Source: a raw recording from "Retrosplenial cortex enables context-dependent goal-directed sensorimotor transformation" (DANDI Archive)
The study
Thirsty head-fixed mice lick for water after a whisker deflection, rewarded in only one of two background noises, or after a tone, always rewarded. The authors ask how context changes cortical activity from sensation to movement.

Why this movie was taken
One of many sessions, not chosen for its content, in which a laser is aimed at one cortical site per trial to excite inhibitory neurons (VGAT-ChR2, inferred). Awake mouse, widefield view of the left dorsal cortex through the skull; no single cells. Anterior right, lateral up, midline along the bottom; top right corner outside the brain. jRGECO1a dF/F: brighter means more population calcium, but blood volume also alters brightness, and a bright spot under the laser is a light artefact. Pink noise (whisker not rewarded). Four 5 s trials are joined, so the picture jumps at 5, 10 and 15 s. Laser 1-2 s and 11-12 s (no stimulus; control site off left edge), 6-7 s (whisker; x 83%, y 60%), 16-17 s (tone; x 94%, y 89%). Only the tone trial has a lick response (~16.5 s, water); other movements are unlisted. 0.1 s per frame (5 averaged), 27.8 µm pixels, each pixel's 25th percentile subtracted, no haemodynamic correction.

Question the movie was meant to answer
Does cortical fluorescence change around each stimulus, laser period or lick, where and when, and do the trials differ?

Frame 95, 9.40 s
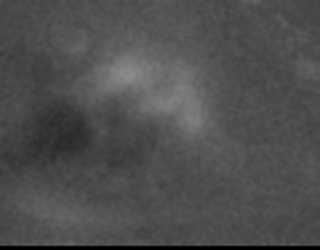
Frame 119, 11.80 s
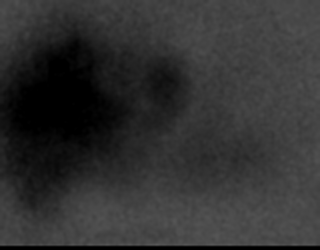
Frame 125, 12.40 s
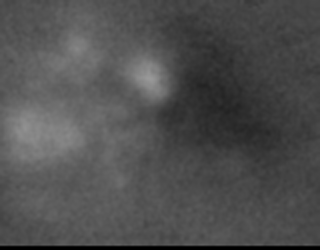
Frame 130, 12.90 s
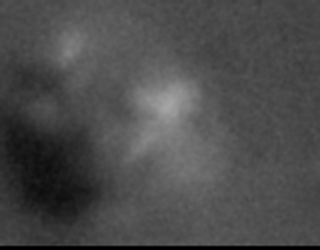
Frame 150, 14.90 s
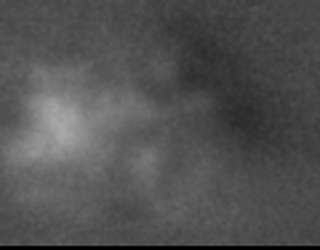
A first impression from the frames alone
Off-cortex control laser is followed both times by immediate, lasting posterior suppression. Seen: probable visual and posterolateral cortex fall within 0.1 s of onset in both control trials, and posterolateral cortex stays low for the whole laser second. The notes find no unlit lull there of that depth and duration. Known: light-driven GABAergic neurons silence neighbours within milliseconds and beyond the lit spot. Inference: light scatters or leaks from the off-field site into posterior cortex, so the control is not neutral. A reaction to seeing the laser, or to sound or heat, is an alternative. This matters because laser effects would normally be measured against this site.

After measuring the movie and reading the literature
"Off-brain" control laser trials may quieten posterior cortex
In four of six trials with the laser parked off the brain (all four without licking, from two mice; neither of the two with licking), cortex at the back and side of the brain dimmed at laser onset and recovered at its end, so this control may not be neutral; the cause is untested.

The tests that would settle the cause could not be run: control-site laser in mice without ChR2, control-site laser against unlit trials, a blocked beam, and masking light. Two of six control trials, both with licking, show no net drop.

In this study a blue laser excites inhibitory neurons at one cortical site per trial, and effects are judged against trials with the beam sent "outside the brain". If that beam still quietens cortex, the yardstick is bent.

In both control trials of the main movie, posterior cortex darkens at laser onset. A posterolateral box falls 3.06 and 3.51 % dF/F, against at most 1.29 % in unlit windows of that movie, and rebounds at laser offset. The time course repeats at r=0.96. The first reader was right, with two corrections: probable visual cortex bounces rather than staying down, and the first trial was falling before the laser.

In a second mouse both no-lick control trials also drop, by 3.03 and 2.14 %, each beyond its own movie's unlit windows, but their fine time courses do not match (r=0.11) and one climbs back above zero during the laser. So the drop is present in 4 of 4 no-lick and 0 of 2 lick control trials. Four no-lick trials with the laser elsewhere lack it (-0.16 to +0.69 %). With the laser on posterolateral cortex itself, the same box falls 1.26 and 1.60 % and rises at offset, even with licking; this shows the measurement works, but also makes the missing drop in lick control trials count somewhat against direct silencing.

What is seen is a laser-locked, reversible dimming. That light reaches ChR2 is inferred, at about 60 %. It fits known biology: light tails excite inhibitory neurons beyond 1 mm, silencing spreads further, and rebound follows (PMC6892606). The main rival is the mouse seeing the beam, though such responses are reported as increases (PMC11543908).

Could processing make it? The per-pixel 25th-percentile subtraction is a constant and cancels in every difference used. Averaging five frames blurs onset to 0.1 s but cannot create a drop. Joins between trials lie 1 s before and 3 s after the laser. Clipping is 0.3 %. The authors' dF/F baseline was not inspected, and no blood correction was applied, though blood is too slow for the onset. Excerpting is the real limit: four trials per movie, six jRGECO1a control trials in all.

The passages read in the paper treat these trials as neutral; its opsin-free imaging control covers wS1 and wM1/2 only. Figure 4C could show the drop but was not available. What is left as new is only that a supposedly off-brain control seems to do what on-brain light is known to do.

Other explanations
1. The mouse sees the beam (about 22 %). For: V1 bounces in a repeatable way after onset in the main movie; a beam on metal or cement may be more visible than one on cortex. Against: published light-leak responses in visual cortex are increases on average (PMC11543908); motor-cortex laser in the main movie is followed by a posterior increase (V1 +2.35 %); the best-held part is posterolateral, not V1. Not testable here.
2. State change, movement or coincidence (about 11 %). For: few trials, no body video here, first trial falling beforehand, second mouse r=0.11, lick trials without a drop. Against: r=0.96 in the main movie, onset and offset locked to the laser, each no-lick control drop beyond its own movie's unlit windows.
3. Mirror or laser sound (about 4 %). For: deepest normalised drop near auditory cortex. Against: four no-lick trials at other sites lack it.
4. Artefact (about 3 %): see the processing check in the full report. Blue light on jRGECO1a brightens it, the wrong sign; blood is too slow for changes within 0.1-0.2 s.

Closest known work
Nearest: PMC6892606 (opened; Li et al. 2019). Same: in VGAT-ChR2 mice blue light tails excite fast-spiking neurons more than 1 mm away at high power, pyramidal silencing reaches a further 1 mm, and rebound follows offset. Different: beam on cortex, spikes. Left as new: a position declared off-brain and used as the control appears to do it, in two mice of this dataset.
PMC11543908 (opened): laser light in mice without opsin, 473 nm included, excites contralateral visual cortex through the retina. Same: unintended cortical effect of the laser. Different: increase on average, fibre inside cortex.
PMC4686123 (opened): deep red light alters behaviour through the retina; 473 nm up to 10 mW did not. Different: no cortical suppression measured.
PMC8324299 (opened): scanning laser inactivation in PV-ChR2 mice compared with no-laser trials; no off-brain site in the passages read.
PMC8018737, PMC12894671 (not opened, search entries): 5 Hz oscillations in mouse visual cortex, relevant to the V1 bounce.

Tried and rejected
Stray-light halo at the left edge: single regression +0.9 %, multi-predictor +0.6 % with similar residuals in non-control trials; not used as proof. Steady V1 suppression: rejected, V1 rebounds. Fine time course as a general signature: rejected, holds in the main movie only. Offset rise alone as a signature: rejected, not specific. Clipping: negligible in the main movie, 0.3 % of pixels. tdTomato movie as a negative: rejected, laser timing uncertain. Eight literature searches gave no report of an off-brain control laser that suppresses cortex; they match titles and abstracts only, so absence is weak.

